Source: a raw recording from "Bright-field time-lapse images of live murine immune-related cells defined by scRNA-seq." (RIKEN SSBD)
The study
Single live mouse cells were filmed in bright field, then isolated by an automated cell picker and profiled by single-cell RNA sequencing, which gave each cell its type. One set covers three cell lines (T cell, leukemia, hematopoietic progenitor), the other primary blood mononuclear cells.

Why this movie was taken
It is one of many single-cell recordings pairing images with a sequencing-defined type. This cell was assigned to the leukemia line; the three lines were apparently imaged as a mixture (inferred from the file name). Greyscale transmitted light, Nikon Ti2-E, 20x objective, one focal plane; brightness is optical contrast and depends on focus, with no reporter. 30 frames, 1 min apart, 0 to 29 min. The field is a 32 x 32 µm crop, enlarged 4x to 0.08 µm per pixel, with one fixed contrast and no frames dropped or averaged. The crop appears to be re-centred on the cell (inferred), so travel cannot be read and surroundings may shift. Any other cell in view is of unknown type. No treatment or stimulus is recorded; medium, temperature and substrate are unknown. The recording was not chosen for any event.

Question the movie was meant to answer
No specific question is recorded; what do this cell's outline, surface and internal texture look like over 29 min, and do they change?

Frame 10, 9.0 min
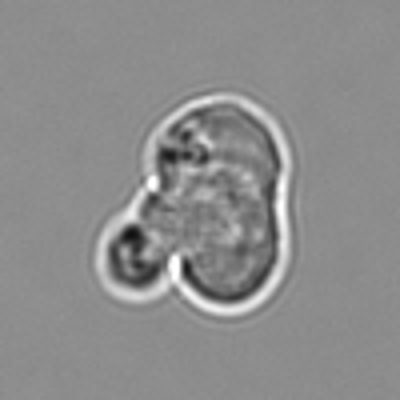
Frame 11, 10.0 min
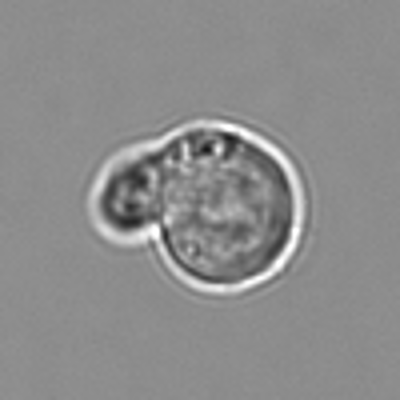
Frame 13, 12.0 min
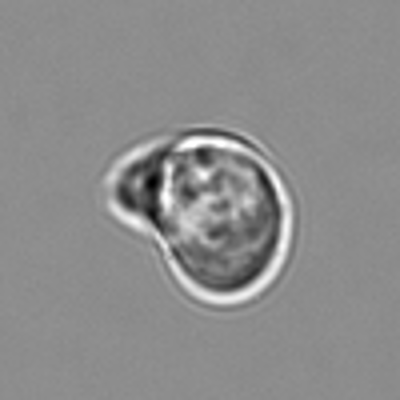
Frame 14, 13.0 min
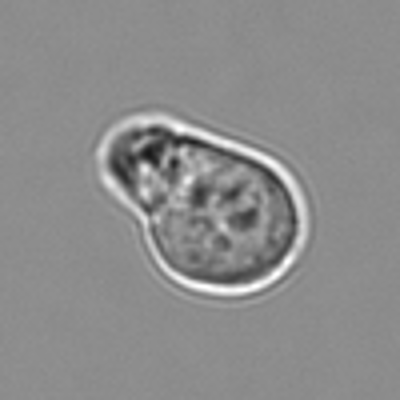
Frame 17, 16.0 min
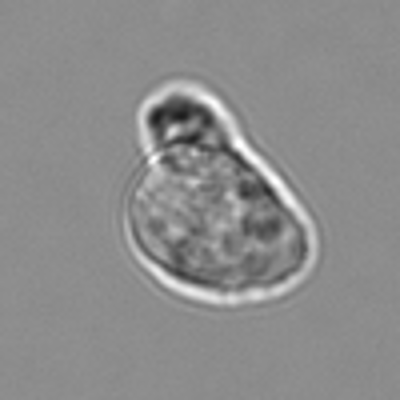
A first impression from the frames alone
The knob enlarges and fills with organelles, while the body becomes cleared of dark granules. Seen: until 9 min the knob stays a compact sphere about 5 µm wide while dark granules move within the body. It broadens from 10 min and is filled with coarse granules at 13 min. Dark patches are again in the body at 15-17 min, so the first loading was partial or reversible. After a second stream at 17-19 min, the body at 20 and 23-25 min has only fine mottling, and the knob is about 7 µm long with several discrete dark bodies. Known: polarised leukocytes collect organelles in a uropod behind the nucleus. The less expected part is a pre-existing small knob that enlarges in apparently two loading episodes without a stimulus. Growth together with loss of granules from the body is stronger evidence of shared cytoplasm than shape alone, though focus and overlap could mimic some of it.

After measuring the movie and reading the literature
Leukaemia cell's knob lengthens; filling is not shown
In one of three knobbed mouse leukaemia cells, a small permanent knob looked larger in its last three usable frames while the body showed less dark material, but the knob did not become denser with granules and a focus change may account for part of it; the knob is probably the known tail (uropod) of a polarised white blood cell.

The tests that would settle transfer between body and knob (volume in a z-stack, membrane continuity, organelle dyes, photoactivation) cannot be run on this movie, and the one density test that can be run went against the claim. If granules were filling the knob, its dark fraction should rise. It goes from 0.57 to 0.53.

What is seen is more modest. A polarised white blood cell carries a tail, the uropod, where organelles gather. This cell has a persistent knob that fits one, with ruffles often on the opposite side. Similar knobs occur in two of three other leukaemia cells, and not in the one T cell or the one progenitor opened. Granules appear at an open-looking neck at 10-13 and 19-20 min, with dark patches in the body between.

The knob's projection is larger late. With tight necks its area, halo included, is 38, 42 and 53 µm² at frames 1-10, 14-19 and 24-26. This rests on three late frames: frames 1-19 alone give no clear trend, and with tight necks frames 20-22 are within the early range. An earlier jump at those frames came from a wider cut. Most of the change is lengthening; width near the tip hardly alters.

The body's dark area halves, from 17.9 to 8.1 µm², but the body is also smaller. Its dark fraction falls only weakly, and almost not at all after allowing for the body's halo (partial rho -0.17), though absolute dark area still falls (-0.57). Body halo weakens while knob halo strengthens, so one focal plane and a tilting cell could have produced part or most of the late change. Cropping and re-centring cannot make a knob, but they hide the direction of travel. No frames were averaged.

I had read the base granule as a sign that the neck moves past it. That does not stand: the spot was already inside at 6-9 min, was outside in one frame by 0.3 µm, and shows no trend.

Lasting knob growth is in one of three knobbed cells; the comparison is imperfect because the other two were cut automatically.

The nearest paper opened, PMC9763939, already shows vesicles gathering in uropods of a leukaemic B line. CLL cells also polarise without added stimulus. What would be new, net transfer in two steps, is not established. No dataset paper was found, and the record is silent.

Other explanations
(1) Focus or tilt change makes the knob look larger and the body plainer. For: both halos shift together late; body dark fraction has partial rho only -0.17 given halo; final frames plainly tilt. Against: granules are sharp at frames 20-21; absolute body dark area keeps partial rho -0.57, knob area 0.42-0.60. About 40 % as main cause of the late change (this is compatible with a uropod).
(2) Neck shifts towards the nucleus and annexes granules. For: the base spot is 0.3 µm on the body side at frame 19 and inside later. Against: it was already inside at frames 7-10 and 15-18 and shows no trend; 0.3 µm is below neck uncertainty. About 5 %.
(3) Attached separate small cell, apoptotic body or particle. For: sharp round knob and dark base line in some frames. Against: open-looking neck, same structure in two other cells. Not excluded without membrane imaging; about 12 %.
(4) Unequal division or late cytokinesis: knob stays small, no mitotic figure seen; about 3 %.
(5) Apoptotic bleb: persists for 26 min with lively ruffling; about 3 %.
The remainder is unassigned.

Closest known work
Nearest: PMC9763939 (opened): B-leukaemia line MEC-1 with pronounced uropods; time-lapse shows endocytic vesicles gathering in the uropod. Differs: human, confined, fluorescent; the passages read do not follow knob size or body depletion. What would be left as new is only a net transfer during enlargement of a standing uropod, and that is not established here.
PMC13503823 (opened): mouse CD8 T cells, endo-lysosomes gather at the uropod with CCL19; differs by stimulus, cell type and label.
PMC8184920 (opened): lysosomes go to the uropod in migrating dendritic cells; differs by cell type and collagen matrix.
PMC7010256 (opened): 10-38 % of human CLL cells polarise spontaneously; no organelle dynamics in passages read.
Passages, not whole papers, were read.

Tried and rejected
My own first reading, that the neck shifts past a stationary granule, is withdrawn: no trend, one frame of 15 on the body side by less than the neck uncertainty. Wide neck cut at frames 20-22: overstated the knob. Opening-based segmentation missed the knob in most frames. Automatic narrowest neck often hit its search limit, so hand necks are still needed; they were placed by one reader, not blinded. Width from the tip is unreliable at frames 3, 9, 10 and 15. Ordinary p values from checks ignore autocorrelation and are not used. Tests that cannot be run here: z-stack volume, membrane continuity, organelle dyes, photoactivation, doublet score.

